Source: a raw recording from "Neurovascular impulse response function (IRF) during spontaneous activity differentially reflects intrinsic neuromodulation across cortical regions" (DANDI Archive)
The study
The authors image the dorsal cortex of awake, head-fixed mice through a wide-field microscope, recording neuronal calcium, a neuromodulator (norepinephrine or acetylcholine) and hemoglobin together, with pupil, whisking and body movement. They ask whether the coupling of neuronal activity to blood vessels depends on neuromodulation and arousal, and differs between regions.

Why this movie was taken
It is one of many spontaneous runs, not chosen for its content; no stimulus. Female Thy1-jRGECO1a mouse with an acetylcholine sensor. One of two imaged hemispheres, front up, midline at left; single cells are not resolved. Panels, left to right, brighter meaning more: calcium (jRGECO1a, -5.4 to +4.8% dF/F); acetylcholine (GRAB-ACh, -5.3 to +1.8%); total hemoglobin (blood volume, -2.2 to +3.6 uM); deoxyhemoglobin (-4.3 to +6.6 uM). Vessel outlines or dimming in panels 1-2 can be artefacts; ruler-straight lines are not tissue. 142 frames, 0-42.3 s, about 0.3 s apart, each averaging 3; smoothed, masked, with no added motion or bleaching correction. Spatial scale not recorded. Pupil (run median 0.72) goes from 0.61 to 0.86 near 16 s, 0.48 near 36 s, then 0.74; whisking stays 0.14-0.25 of run maximum.

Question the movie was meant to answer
How do calcium, acetylcholine, blood volume and deoxyhemoglobin vary over time and across the cortex, and how do they relate to each other and to pupil size?

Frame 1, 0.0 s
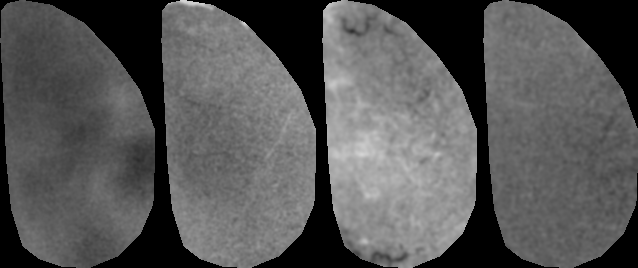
Through the skull window we see one hemisphere of awake mouse dorsal cortex, where neurons, cholinergic input and blood supply interact. In Thy1 mice, jRGECO1a is carried mainly by excitatory neurons, so each patch sums the calcium of many cell bodies and neuropil. GRAB-ACh reports acetylcholine, released largely by basal forebrain axons that are more active with arousal. From other work, local activity dilates arterioles within about a second or two; volume rises, and inflowing oxygenated blood usually washes deoxyhemoglobin out. Neuromodulators can also act on vessels, and the run asks whether this coupling shifts with arousal and region.

At the start, the pupil (0.61) is below its run median, suggesting modest arousal. Calcium is low to middling but uneven: a lateral, mid-posterior territory is quietest, bordered by slightly more active cortex, so areas are not acting as one. Acetylcholine is mid-range and fairly uniform. Blood volume is somewhat raised, most along medial and central cortex, while deoxyhemoglobin sits near baseline and is almost flat. That volume pattern does not mirror the calcium, perhaps because vessels still reflect activity from before the movie began; one frame cannot test this.

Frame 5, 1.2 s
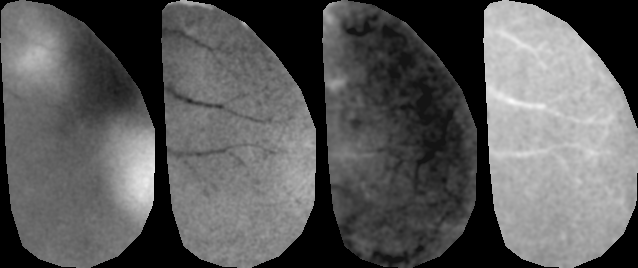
Blood supply falls while neurons switch back on: vessels and neurons move in opposite directions here. Blood volume drops within 0.3 s along branching surface vessels in anterolateral cortex, then across most of the hemisphere, least near the midline. These are probably middle cerebral artery branches constricting. Deoxyhemoglobin rises slightly later, mainly from 0.6 s, throughout the tissue and in separate vessels running toward the midline, probably draining veins. This fits reduced inflow, with neurons extracting more oxygen from slower blood.

Calcium first sinks laterally and centrally, then rises from 0.9 s in an anteromedial patch, probably secondary motor cortex, and in the lateral mid-posterior territory, the quietest at the start. The anterolateral cortex between them stays low. This burst follows the onset of the volume fall, so it cannot have triggered it; earlier quiet or an arousal-related constricting signal is possible.

GRAB-ACh dips a little with calcium at 0.3 s and has recovered by 1.2 s. It brightens by about 1% over the lateral burst but not over the anteromedial one, so local release is possible beside optical crosstalk. Its dark vessels match deoxyhemoglobin-rich veins and reflect light absorption.

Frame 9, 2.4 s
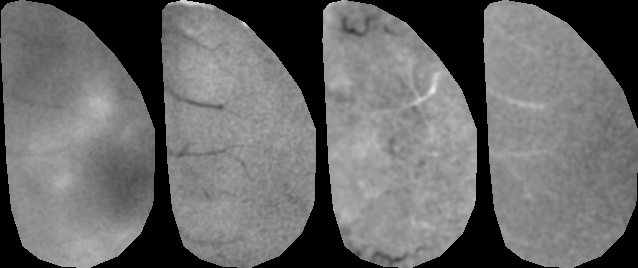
The cortex refills with oxygenated blood, ending the low-flow episode. Deoxyhemoglobin peaks at 1.5 s while volume is already recovering; by 1.8 s a branching anterolateral artery, probably a middle cerebral branch, holds more blood than the tissue around it. Deoxyhemoglobin then clears from an oblique lateral vessel first and from the medial venous trunks last, as expected if fresh blood arrives laterally and pushes deoxygenated blood toward midline sinuses. This supports the earlier reading of reduced inflow.

The earlier calcium bursts end by 1.5 s, and the lateral mid-posterior territory falls below its neighbours. From 1.8 s, anterolateral cortex between the two burst sites becomes active, and by 2.4 s calcium also rises across medial and posterior cortex. Refilling is widespread and precedes this wave, so the wave cannot have started it; vasomotion, a systemic change or a delayed response to the earlier bursts is possible. The focus first overlaps the artery, so blood-related artefact may contribute.

GRAB-ACh brightens across the hemisphere by more than 1% between 1.8 and 2.4 s, together with the calcium wave. Clearing deoxyhemoglobin explains some of this and the fading vessel shadows, but a broad acetylcholine rise probably accompanies the activity.

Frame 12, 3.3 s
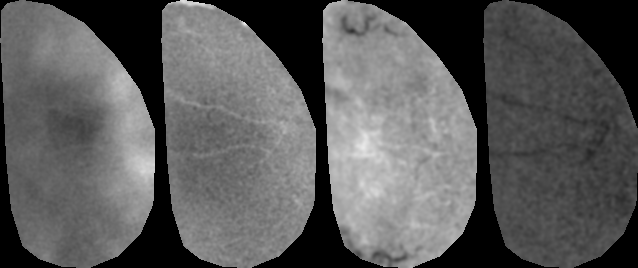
The cortex now overshoots into hyperaemia: oxygenated blood arrives faster than tissue uses its oxygen. Deoxyhemoglobin falls below baseline across the hemisphere, and by 3.3 s the veins that run toward the midline hold less of it than surrounding tissue. The artery that led the refilling loses its contrast by 3.3 s, while blood volume rises mainly in medial, mid-posterior cortex. Neurons there were active around 2.4 s, so dilation driven by that activity may be adding to the refill. The match is only partial, since neither the strong anterolateral focus nor the posterior edge, active at 2.7 s, shows the greatest filling.

Calcium activity shifts laterally and then backward: the anterolateral focus enlarges at 3.0 s, and by 3.3 s the formerly quiet lateral mid-posterior territory is the most active while central cortex falls quiet. This resembles a travelling cortical wave.

GRAB-ACh reaches its highest level so far at 2.7 s, about 2% above its level at 1.8 s and across the whole hemisphere, at the same moment as the broad calcium peak. It then falls back by 3.3 s, most centrally, although deoxyhemoglobin is still clearing. This looks like a brief, widespread pulse of acetylcholine accompanying the cortical activity; the bright veins reflect cleared deoxyhemoglobin.

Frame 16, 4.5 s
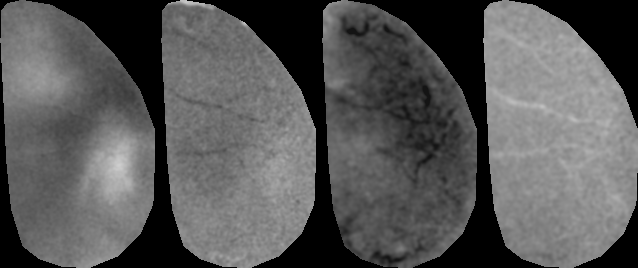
The cortex enters a second low-flow episode, its trough about 3 s after the first, which favours a recurring vascular oscillation such as vasomotion. Blood volume starts to slip at 3.6 s, and by 3.9 s branches of the probable middle cerebral artery stand out as emptied. Loss is deepest across anterolateral cortex at 4.2 s; by 4.5 s tissue there partly refills while the branches stay low, and the deficit has spread medially. Deoxyhemoglobin jumps throughout the tissue at 4.2 s and is higher still in the draining veins at 4.5 s, consistent with slower inflow and blood passing downstream.

Calcium quiets centrally, then laterally, by 3.9 s, but anterolateral neurons are still active as their arteries empty, so local silence does not explain the fall. At 4.5 s the same anteromedial and lateral mid-posterior territories burst together again, after the volume fall, suggesting a shared slow rhythm, though two cycles cannot prove it.

GRAB-ACh vessels reverse contrast with deoxyhemoglobin; a faint lateral brightening overlaps the calcium burst and could be acetylcholine or optical crosstalk.

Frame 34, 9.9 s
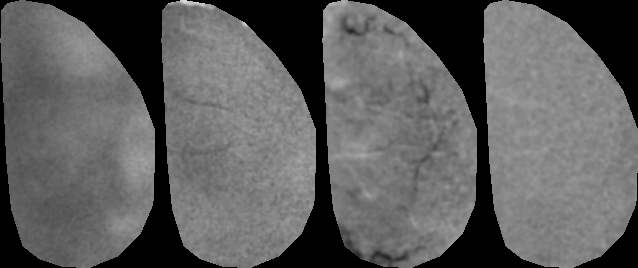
The slow vascular rhythm runs through a third cycle and then weakens. Deoxyhemoglobin peaks in tissue and draining veins at 5.1 s, and by 5.4 s an anterolateral arterial branch again holds more blood than its surroundings. Hyperaemia follows at 6.3 s with deoxyhemoglobin cleared. Lateral arterial branches empty again at 7.2 s, 3 s after the last trough, and the deoxyhemoglobin surge at 7.8 s is weaker. At 9.9 s the arteries dip only slightly and deoxyhemoglobin stays nearly flat, so inflow now stays closer to oxygen demand.

Neurons do not fade with the rhythm. Activity occupies anterolateral cortex during refilling, returns to the anteromedial and lateral mid-posterior territories at the 7.2 s trough, and crosses central cortex at 7.5 s; after a lull near 8.4 s a long lateral band is active again at 9.6 s while the vessels hardly swing. The vascular cycle and the lateral bursts can therefore separate.

Acetylcholine probably rises in brief pulses at 4.8, 5.7 and 7.5 s. GRAB-ACh brightens over the whole hemisphere at 7.5 s while deoxyhemoglobin is still climbing, so absorption cannot produce it, and mean calcium peaks with it. It has fallen back by 8.1 s as calcium quiets.

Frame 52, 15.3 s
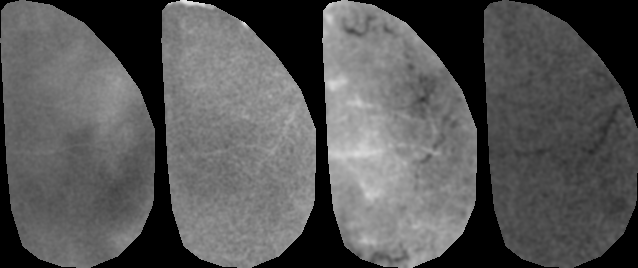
The slow vascular rhythm, which had nearly faded, returns as the pupil widens toward its 16 s peak. Anterolateral arterial branches empty from 12.0 s, and by 13.5 s volume has fallen moderately across most of the hemisphere and deoxyhemoglobin has jumped in tissue and draining veins. At 14.4 s fresh blood fills medial and mid-posterior cortex while the medial veins still carry deoxygenated blood; by 15.3 s deoxyhemoglobin is well below baseline, with an oblique lateral vessel cleared most.

Central neurons fire together at 11.4 s. A lateral mid-posterior calcium burst then lasts from 12.0 to 12.9 s beside quiet anterolateral cortex. By 13.5 s both lateral territories are deeply quiet, and anterolateral neurons recover only by 15.3 s, after refilling. In earlier cycles these neurons were active during refilling, so the phase relation is loose.

GRAB-ACh dims at 10.8 and 12.6 s with deoxyhemoglobin nearly flat, brightens between them with the central activity at 11.4 s, and dims again at 13.5 s when calcium falls broadly. Brief, widespread acetylcholine fluctuations that follow overall cortical activity are the likeliest reading. No sustained acetylcholine rise accompanies the widening pupil yet.

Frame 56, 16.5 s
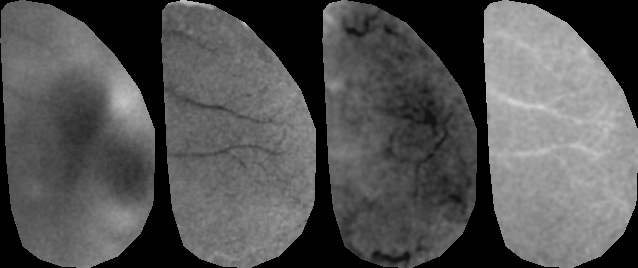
The cortex enters another low-flow episode at the pupil peak, about 3 s after the previous one. The probable middle cerebral branches begin emptying at 15.6 s, and by 16.2 s blood volume has fallen across most of the hemisphere, deepest laterally. Deoxyhemoglobin follows, rising through the tissue at 16.2 s and standing out in draining veins by 16.5 s, as expected when slowed blood gives up more oxygen before draining. Arousal-linked constriction could deepen this trough, but its timing also fits the existing rhythm.

Neurons fire in a fast sequence: the anterolateral edge is active at 15.6 s and the lateral mid-posterior territory from 15.9 s. The latter peaks at 16.2 s with an anteromedial patch, then falls deeply quiet within 0.3 s as central cortex silences and the anterolateral edge stays active. This trough-phase pairing restores some support for the shared rhythm.

Acetylcholine shows no broad rise at the pupil peak. A faint lateral GRAB-ACh brightening at 16.2 s overlaps the calcium burst, so crosstalk remains possible; later vein shadows reflect deoxyhemoglobin absorption.

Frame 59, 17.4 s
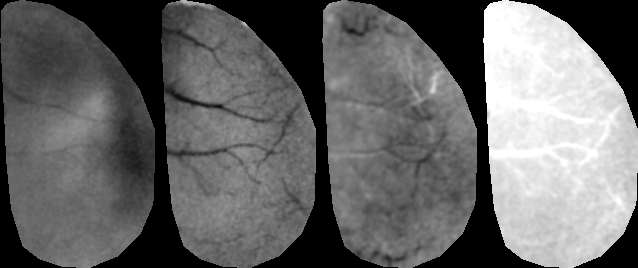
The cortex begins to refill while its oxygen debt still grows. Blood volume recovers through the tissue from 16.8 s, and by 17.4 s an anterolateral branch, probably arterial, holds more blood than its surroundings. Deoxyhemoglobin nonetheless climbs throughout the hemisphere, reaching the top of the displayed range anteriorly and in the veins. This fits blood deoxygenated during slow flow not yet being washed out. An oblique lateral vessel, which overlies an arterial feeder, also turns rich in deoxyhemoglobin at 17.1 s. Together with the tissue-wide surge this allows a systemic contribution, such as a pause in breathing that lowers arterial oxygen.

Anterolateral neurons switch off by 17.1 s, joining the lateral territory in a deep, continuous trough, while central cortex recovers and a patch just medial to the trough becomes active at 17.4 s. Refilling began before this patch, so the patch cannot have triggered it.

GRAB-ACh brightens by more than 1% in central cortex after 16.8 s, against rising deoxyhemoglobin, while posterior cortex hardly changes. Absorption should dim it, so a regional acetylcholine rise after the pupil peak is possible, though calcium recovers in the same place; the darker veins still reflect absorption.

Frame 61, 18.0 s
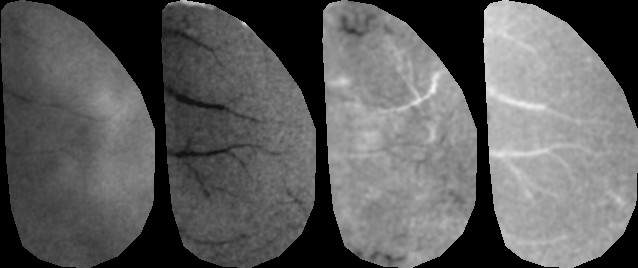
Fresh blood now washes out the oxygen debt, so inflow overtakes oxygen use. The probable middle cerebral branch fills further and its blood-rich length extends medially by 17.7 s; a second branch behind it fills by 18.0 s as tissue volume rises everywhere, most in the anterolateral cortex around these branches. Deoxyhemoglobin drops steeply through the tissue. The oblique lateral vessel loses its excess by 17.7 s, while medial trunks stay deoxygenated at 18.0 s, repeating the earlier clearance order.

The lateral calcium trough ends within about 0.6 s: activity shifts outward from the patch beside it into anterolateral cortex at 17.7 s, then spreads diffusely along the lateral side while posteromedial neurons quiet. Recovery again trails refilling, so it cannot have started it.

GRAB-ACh dims over anteromedial, central, medial and posterior cortex, where calcium falls or stays low, and holds steady laterally, where calcium recovers. Deoxyhemoglobin is falling at the same time, which should brighten the tissue, so a real acetylcholine decline over the quieting cortex is likely and any rise after the pupil peak was brief; crosstalk may add a little.

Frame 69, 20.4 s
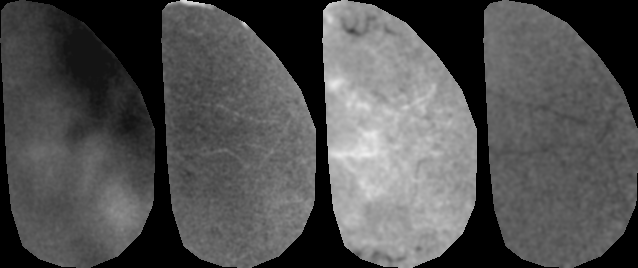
The cortex passes through a shallow flow dip and then into hyperaemia, with inflow exceeding oxygen use. Refilling peaks briefly at 18.3 s, then blood volume falls by 18.9 s, mostly laterally, about 2.5 s after the last trough. Deoxyhemoglobin rises little, so the dip barely starves the tissue. By 19.8 s volume is high throughout, about equally in anterolateral, central and medial cortex, and by 20.1 s deoxyhemoglobin is below baseline.

Neurons are broadly active in medial cortex at 18.9 s. Activity then concentrates anterolaterally by 19.5 s and appears in lateral posterior cortex by 20.1 s, while anterolateral neurons fall deeply silent by 20.4 s. This resembles the sequence near 3 s. Unlike then, the anterolateral focus is followed within about 0.5 s by the largest local gain in blood volume, and the medial activity leads the medial filling by about a second. Both fit neurovascular coupling, although the whole hemisphere refills together.

GRAB-ACh brightens broadly by 1.5% at 18.9 s with calcium, while hemoglobin changes too little to explain it, then dims by 20.1 s as calcium quiets. Acetylcholine probably rose for about half a second together with the cortical activity.

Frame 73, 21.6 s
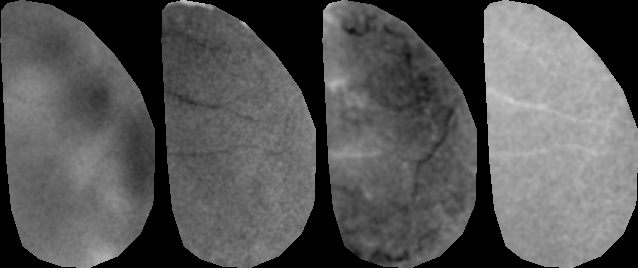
The cortex swings from hyperaemia into another low-flow episode, about 3 s after the shallow dip, so the vascular rhythm is strengthening again. The probable middle cerebral branch shows less blood than its surroundings first in its thin posterior segment, faintly at 20.4 s, then along its wider lateral course by 21.3 s, suggesting constriction spreading along the vessel. Blood volume falls most anterolaterally and least near the midline. Deoxyhemoglobin rises through the tissue at 21.3 s and stands out in the draining veins only at 21.6 s, as expected for downstream passage.

Lateral mid-posterior neurons burst at 20.7 s and are quiet by 21.6 s, when medial and posterior cortex is more active. The burst precedes most of the volume loss, so the "burst after vascular onset" order is not fixed.

GRAB-ACh brightens laterally by about 1% with this burst, so local release or crosstalk is possible. Elsewhere it stays low and shifts by only a few tenths of a percent, with no clear acetylcholine event.

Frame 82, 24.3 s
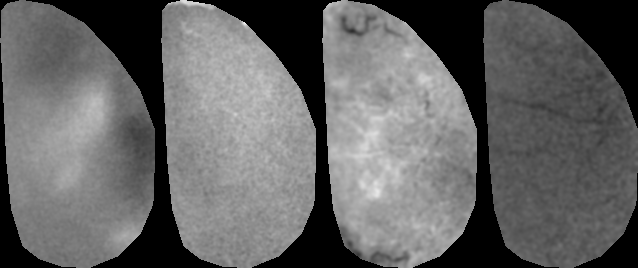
The cortex repays its oxygen debt and enters hyperaemia, completing another vascular cycle. Blood volume is already recovering at 22.2 s while deoxyhemoglobin peaks in tissue and veins; by 24.0 s volume is high, especially medially mid-posterior, and deoxyhemoglobin is below baseline.

Anterolateral and lateral neurons fall silent together at 21.9 s, among the deepest calcium troughs so far. Medial neurons are quiet at 22.2 s, as refilling begins, but active at 23.4 s, so their activity could add to the later medial filling. Neurons at the lateral edge burst at 22.5 s, anterolateral neurons fire at 23.1 s, and a central band activates at 24.3 s.

An oblique lateral vessel gains and loses deoxyhemoglobin slightly before the medial veins. It lies over the lateral course of the probable middle cerebral branch, so arterial oxygen itself may be swinging; a vein alongside or imperfect hemoglobin separation is possible.

GRAB-ACh sinks to its lowest so far at 22.8 s, rises by about 2% at 23.4 s, dims at 24.0 s and rebounds at 24.3 s despite sustained high volume. Acetylcholine probably fluctuates broadly with overall cortical activity: the focal calcium patches are hardly copied, arguing against simple crosstalk.

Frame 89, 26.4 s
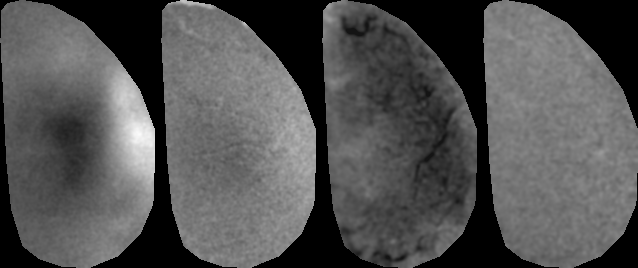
The cortex holds its hyperaemia until about 25.5 s, then drops into another low-flow episode. This trough comes about 5 s after the last, so the rhythm is not a fixed 3 s clock. Broad calcium activity, centred on the central band and joined by the posterior edge at 25.2 s, may have prolonged the filling through neurovascular coupling.

Acetylcholine rises with it. GRAB-ACh stays raised from 24.3 s and reaches its highest level so far at 25.2 s, brightest anteriorly, despite high blood volume, while the pupil, which had been shrinking, widens slightly (0.63 to 0.68). This is a short rise in arousal in which cortex and cholinergic input probably act together.

An anterolateral arterial branch begins emptying at 25.8 s, the longer lateral branches by 26.1 s, and most tissue except medial cortex by 26.4 s. Deoxyhemoglobin rises through the tissue but hardly exceeds it in veins yet, an early stage of slowed flow.

Neurons quiet centrally at 25.8 s and almost everywhere at 26.1 s. Lateral neurons then burst within 0.3 s while central cortex falls deeper, so this burst cannot have started the constriction. GRAB-ACh falls with the general quieting and stays brighter only over the lateral burst.

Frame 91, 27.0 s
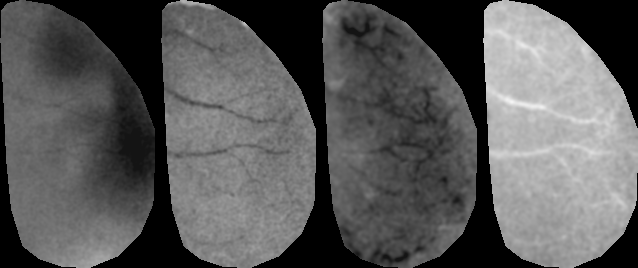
The cortex reaches the oxygen-poor phase of this low-flow episode. Blood volume is lowest at 26.7 s and begins a slight recovery by 27.0 s, when the long lateral arterial branch no longer stands out as emptied, yet deoxyhemoglobin surges through the tissue and climbs higher still in the veins draining toward the midline. This repeats the earlier delay between the flow dip and its oxygen cost. Blood-poor vessels now extend medially, but some overlap the veins, so venous emptying or imperfect hemoglobin separation may contribute.

Lateral neurons end their burst by 26.7 s, leaving a weaker anterolateral patch, and at 27.0 s the lateral territory is deeply silent while an anterior patch quiets and central cortex recovers. This burst-then-silence resembles 16.2–16.5 s and probably reflects network inhibition or withdrawn drive.

GRAB-ACh follows both changes in a muted way: it falls by about 1% over the silenced lateral territory and rises by about 1% centrally, where calcium recovers, even though deoxyhemoglobin is climbing. Absorption cannot explain the central rise; local acetylcholine release or some calcium crosstalk can. The darkened veins reflect absorption.

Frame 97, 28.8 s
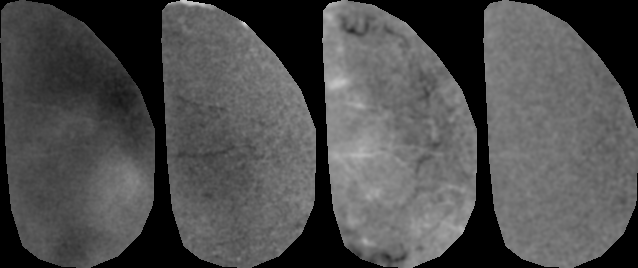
The cortex repays this oxygen debt but refills only briefly. Deoxyhemoglobin peaks at 27.3 s, also filling the oblique lateral vessel, which clears before the medial veins. Blood volume jumps at 27.6 s, first along thin lateral branches near that vessel; by 28.2–28.5 s the medial veins hold extra blood but little extra deoxyhemoglobin, as expected when fresh blood passes downstream. Since the oblique vessel lies over an arterial feeder, a brief arterial oxygen drop could add to the debt; in other awake mice, changes in breathing rate over a few seconds alter oxygen in pial arteries [PMC6893036]. By 28.8 s deoxyhemoglobin is near baseline and lateral branches are losing blood again.

Lateral neurons stay mostly quiet until 28.2 s, when central and posterior cortex is active, after refilling. At 28.8 s the lateral mid-posterior territory begins to burst as lateral volume falls, beside quiet anterolateral cortex.

GRAB-ACh drops by more than 1% at 27.6 s, although deoxyhemoglobin has just passed its peak, rebounds at 28.2 s and dims medially at 28.5 s. Mean calcium follows the same course, so absorption is a poor explanation and acetylcholine probably varies with overall activity; the start of the lateral burst is not copied.

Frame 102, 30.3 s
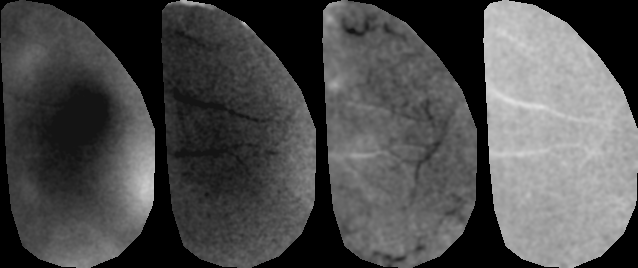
The cortex enters another low-flow episode, its trough about 3.5 s after the last but shallower, and acetylcholine probably falls with it. Lateral arterial branches empty progressively and stand out by 29.4 s; tissue volume then falls, while deoxyhemoglobin climbs from 29.4 s and fills the veins toward the midline from 29.7 s, still rising at 30.3 s.

Lateral mid-posterior neurons burst most strongly at 29.1 s and are deeply silent by 29.7 s. Silence then deepens in central cortex while the lateral edge reactivates, first anteriorly at 30.0 s, then posteriorly at 30.3 s. The strong burst brings no lateral filling over the next second, so the constricting phase apparently outweighs local dilation.

GRAB-ACh dims broadly from 29.7 s, most medially and centrally, where calcium also sinks by 30.0 s. Deoxyhemoglobin is lower now than at its 27.3 s peak, when GRAB-ACh was brighter, so absorption alone cannot explain the fall. The deep lateral calcium silence is hardly copied, which argues against simple crosstalk. A real acetylcholine decline, with drive withdrawn from medial and central neurons, is plausible, and fits a pupil that has shrunk from 0.68 to 0.59 since about 26 s.

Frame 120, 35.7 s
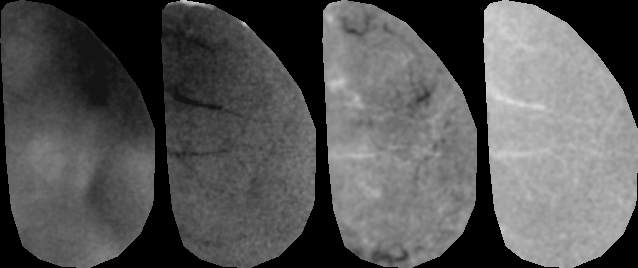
The cortex repays its oxygen debt, passes through one more flow dip, then settles into weaker vascular swings as the pupil nears its minimum. Deoxyhemoglobin peaks in tissue and veins at about 31 s while blood volume recovers; hyperaemia clears it by 32.1 s. Lateral arterial branches empty again at 33.0 s, about 3 s after the last trough, and deoxyhemoglobin rises by 33.9 s. Later changes are smaller, and tissue and medial veins stay moderately deoxygenated to 35.7 s.

Neurons reorganise within each second: the central silence is gone by 30.9 s, and a central-to-anterolateral band fires at 33.0 s, before volume recovers. Neurovascular coupling could contribute, but the refill is broader than the band. By 35.7 s anterolateral neurons are deeply silent beside a locally emptied arterial branch, while medial mid-posterior cortex is relatively active.

GRAB-ACh flashes up by about 1.5% with broad calcium activity at 30.9 s, for one frame, and by 31.5 s is low again. It then stays near its lowest level of the movie, deepest anteromedially from 33.3 s, as the pupil shrinks to about 0.5. Earlier deoxyhemoglobin peaks of this size came with brighter GRAB-ACh, so a sustained acetylcholine decline with falling arousal is probable.

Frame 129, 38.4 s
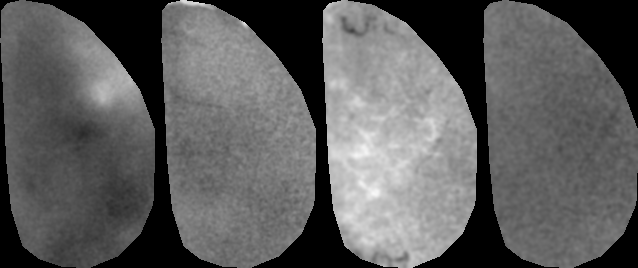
The cortex leaves its low-arousal lull with a broad acetylcholine rise, followed by strong hyperaemia. GRAB-ACh is still at its floor at 37.2 s, having stayed low anteromedially for about four seconds around the pupil minimum. It then brightens across the hemisphere by nearly 2% within 0.3 s at 37.5 s and stays raised, so the low period was not bleaching. Deoxyhemoglobin barely changes at that step, and at 37.8 s anterior GRAB-ACh has risen by over 3% while anterior calcium has only returned to its average, so absorption or simple crosstalk cannot easily explain it. Renewed basal forebrain drive is probable.

Medial mid-posterior vessels begin filling by 36.6 s, after central neurons became active at 36.3 s but before the acetylcholine jump, so acetylcholine cannot have started it. Lateral mid-posterior cortex, deeply silent at 37.2 s, fills less; this regional match supports neurovascular coupling. Filling peaks at 38.4 s, somewhat under a second after widespread medial and posterior calcium activity at 37.5–37.8 s, as deoxyhemoglobin drops sharply and veins clear. Acetylcholine could have amplified this later inflow. The new anterolateral calcium burst arrives too late to have caused it.

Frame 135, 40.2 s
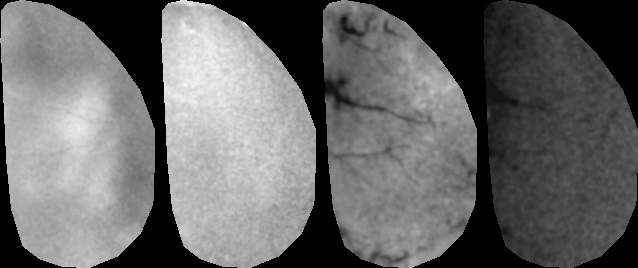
Arousal systems drive the cortex harder: acetylcholine steps up to a second, higher level and is followed by widespread firing. GRAB-ACh jumps by about 1% at 39.3 s across the hemisphere and is then brightest anteriorly, while deoxyhemoglobin barely changes and calcium rises only modestly. Falling blood volume contributes too little to explain it, so real release is probable. The posterior edge then activates by 39.9 s, and at 40.2 s central and medial neurons fire together, leaving lateral mid-posterior cortex quieter.

The hyperaemia ends meanwhile, with lateral branches emptying by 39.0 s beside an anterolateral burst at its peak. Anterolateral tissue then holds relatively more blood by 39.9 s, about a second later, as local neurovascular coupling would predict.

At 40.2 s the medial veins abruptly lose both volume and deoxyhemoglobin, most near the midline and in the more anterior vein. Reduced arterial inflow should raise deoxyhemoglobin, so this differs from earlier troughs. In other awake mice the large midline draining veins lose blood at the start of locomotion, before cortical blood volume rises, perhaps making room for it [PMC11931294]; a body movement here is a guess. The vessels keep their positions, so sideways brain motion is an unlikely cause, though movement in depth is not excluded.

